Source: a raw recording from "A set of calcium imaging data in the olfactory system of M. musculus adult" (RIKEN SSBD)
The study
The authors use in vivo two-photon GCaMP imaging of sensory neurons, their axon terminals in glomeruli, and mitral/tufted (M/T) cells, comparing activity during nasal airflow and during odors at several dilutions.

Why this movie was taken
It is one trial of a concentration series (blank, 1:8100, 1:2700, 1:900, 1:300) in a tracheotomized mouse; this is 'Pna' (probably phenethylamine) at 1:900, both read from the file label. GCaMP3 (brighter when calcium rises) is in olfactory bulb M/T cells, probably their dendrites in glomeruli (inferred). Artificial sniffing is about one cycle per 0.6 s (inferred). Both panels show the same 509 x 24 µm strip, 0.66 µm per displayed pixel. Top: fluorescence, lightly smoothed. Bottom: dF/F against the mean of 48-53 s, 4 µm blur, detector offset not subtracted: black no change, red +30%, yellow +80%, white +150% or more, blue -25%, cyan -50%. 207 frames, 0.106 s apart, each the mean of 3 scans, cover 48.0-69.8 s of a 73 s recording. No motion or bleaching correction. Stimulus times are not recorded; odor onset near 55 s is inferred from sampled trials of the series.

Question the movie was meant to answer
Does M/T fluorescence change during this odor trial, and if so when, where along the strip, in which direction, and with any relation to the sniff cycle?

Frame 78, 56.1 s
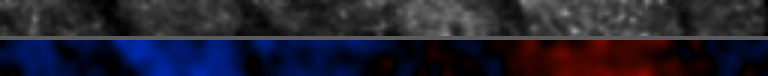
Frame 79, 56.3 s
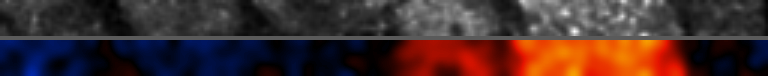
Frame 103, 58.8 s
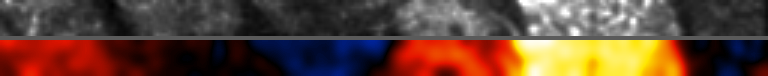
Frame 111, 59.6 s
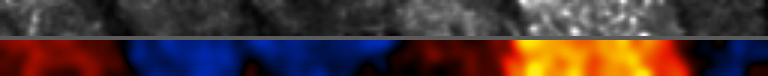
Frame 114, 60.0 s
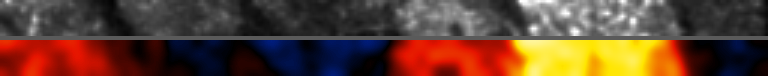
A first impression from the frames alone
M/T dendrites are recruited slowly over about ten sniffs and peak only as the odor response next door collapses. Seen: sniff crests in the first glomerulus climb from about +1% through +13%, +21%, +24-27% and +36-38% to +51% at 62.4-62.5 s, while the fifth peaks on its second odor sniff and declines. The first's largest pulse falls on the sniff where the fifth loses its pulse. Inference: receptor neurons may be weakly tuned or reached slowly as odor crosses the mucus, local inhibition may fade, or an off-response may add to a slow on-response. A slow GCaMP3 integrator alone is unlikely, because the other patches with the same sensor follow each sniff. The notes describe the ramp but do not explain why its maximum falls at probable odor end.

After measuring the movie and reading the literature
One smell-bulb patch peaks when odor likely ends
In one mouse, one patch of olfactory-bulb nerve-cell branches reached its maximum on the sniff when a neighboring patch's odor response began to collapse, in 4 of 4 odor trials; in the 2 weakest this was clearly a separate one-sniff burst, but a smaller burst in the no-odor trial leaves its cause open.

The tests that would settle the cause, varying odor duration and a valve-only control, cannot be run here, and the blank came out partly against an odor-specific cause.

The observation itself holds. At 1:900, the first glomerulus (G1) climbs sniff by sniff to about 87% and peaks at 122% at 62.4 s, on the sniff where the strongly driven fifth (G5) drops from 147 to 90%. The color panel gives 52%. Lateral motion is at most 0.2 pixel, saturation negligible and sniff phase steady; axial motion is only indirectly checked.

The late maximum repeats in 4 of 4 odor trials, 6.24 s after the steepest G5 rise each time, although this trial's stimulus came about 0.9 s late. It follows the stimulus, not the clock. The ramp does not always come with it. Its slope is about 2% per sniff at 1:8100 and 1:2700, 8% at 1:900 and 13% at 1:300. At the two weak doses a near-plateau ends in a jump of 54 and 46% over the fitted line, more than anywhere else in the trial. Slow recruitment alone cannot give that; an off-response added to an on-response, one of the reader's options, can.

The strong doses are weaker evidence. There the excess over the line is 16 and 27%, less than during the onset rise, and neighbors G2 and G3 rise with it. A separate pulse is therefore clear in 2 of 4 odor trials and only suggestive in the movie under study.

The blank, which the reader named as a refutation, pulses at the end (21%) and the start (19-21%), with raw sizes near those of the odor trials. It is not a clean blank: G4 and G5 rise by about 69 and 64%, as residual odor or a flow change would produce. Its timing also differs, 5.71 s from the G5 rise. A switching transient to which G1 is sensitive is as likely as a true response to falling odor or release from inhibition. A gross flow change is disfavored because G2 keeps its sniff modulation.

The ramp is already known in M/T glomeruli (PMC8059884), and glomerular OFF responses are known too (PMC13066794), with concentration scaling untested. What remains is a combination in one glomerulus of one mouse, one trial per dose: a new case of a known kind. The source paper was not available and may plot it.

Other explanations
1. Slow recruitment alone (odor build-up, weak tuning, GCaMP3 integration). For: the ramp steepens with dose, and at 1:900 and 1:300 the last step is not clearly above it. Against: at 1:8100 and 1:2700 near-plateaus end in a pulse. About 0.05 as an account of all trials; likely for the ramp itself.
2. Valve, pressure, dead-volume or contaminant transient. For: G1 pulses at start and end of the blank, raw size 0.046 and 0.056 against 0.040-0.075 in odor trials. Against: no comparable separate onset pulse in odor trials (first-sniff crests about 18-22% in three, none in the main); G2 sniff modulation is unchanged in the blank's terminal cycle (44 versus 36-42%), so no gross flow change. The start of the blank is not G1-specific: G4 and G3 also rise from that sniff. 0.45; not excluded.
3. Release of lateral inhibition. For: at strong doses suppressed G2, G3 and G6 rise with or one sniff after G1. Against: G1 pulses while G5 is only beginning to fall, and at 1:8100 where G2 and G3 are hardly suppressed. Part of the 0.45.
4. Preference for intermediate concentration, crossed as odor falls. Fits the blank's two pulses; against it, the on-response grows at the strong doses and no rising-phase pulse is seen. Low, part of the 0.45.
5. Motion, focus, altered sniffing: lateral shift at most 0.2 px, sniff phase steady, contrast change small. About 0.03.

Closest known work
Nearest: PMC13066794 (passages opened): M/T glomerular dendrites in awake mice, OFF responses anticorrelated with ON, tentatively release of inhibition; scaling across concentrations untested. Same: glomerular M/T calcium signal after odor. Differs: here the late maximum is in a glomerulus that is also ON-excited, in a one-mouse dose series with steady sniffing.
PMC8059884 (passages opened): slow facilitating M/T glomeruli, with rising concentration adding adaptation in strong and slow growth in weak ones. This already covers the ramp. No terminal pulse in the passages read.
PMC6397952 (opened): single-sniff M/T spike responses to two-fold concentration steps; 46 of 49 follow the sign of the step. Differs: increases to a decrement are the rare kind.
PMC3578271 (passages opened): juxtaglomerular OFF cells proved by varying odor duration. Differs: interneurons.
PMC3610170 (passages opened): M/T offset responses can follow sniff bursts. Differs: sniff phase steady here.
PMC11908152 (searched inside): non-monotonic M/T glomeruli; no passage on odor offset found.
Left as new: only the combination, in one glomerulus, of a dose-graded ramp and a terminal pulse without the same dose order.

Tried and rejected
Motion, saturation, repeated frames, sniff-phase slip, loss of texture contrast: none explains it. Restriction to the bright process at x about 33: the rest of G1 shows the late excess in odor trials; in the blank it ranks 2 of 33 there, behind the onset. My own stronger claim, a separate G1-specific pulse in all four odor trials, did not survive the sliding-window and fitted-line test at 1:900 and 1:300. An octanal trial as an odor control was not in the list. Source paper not found.

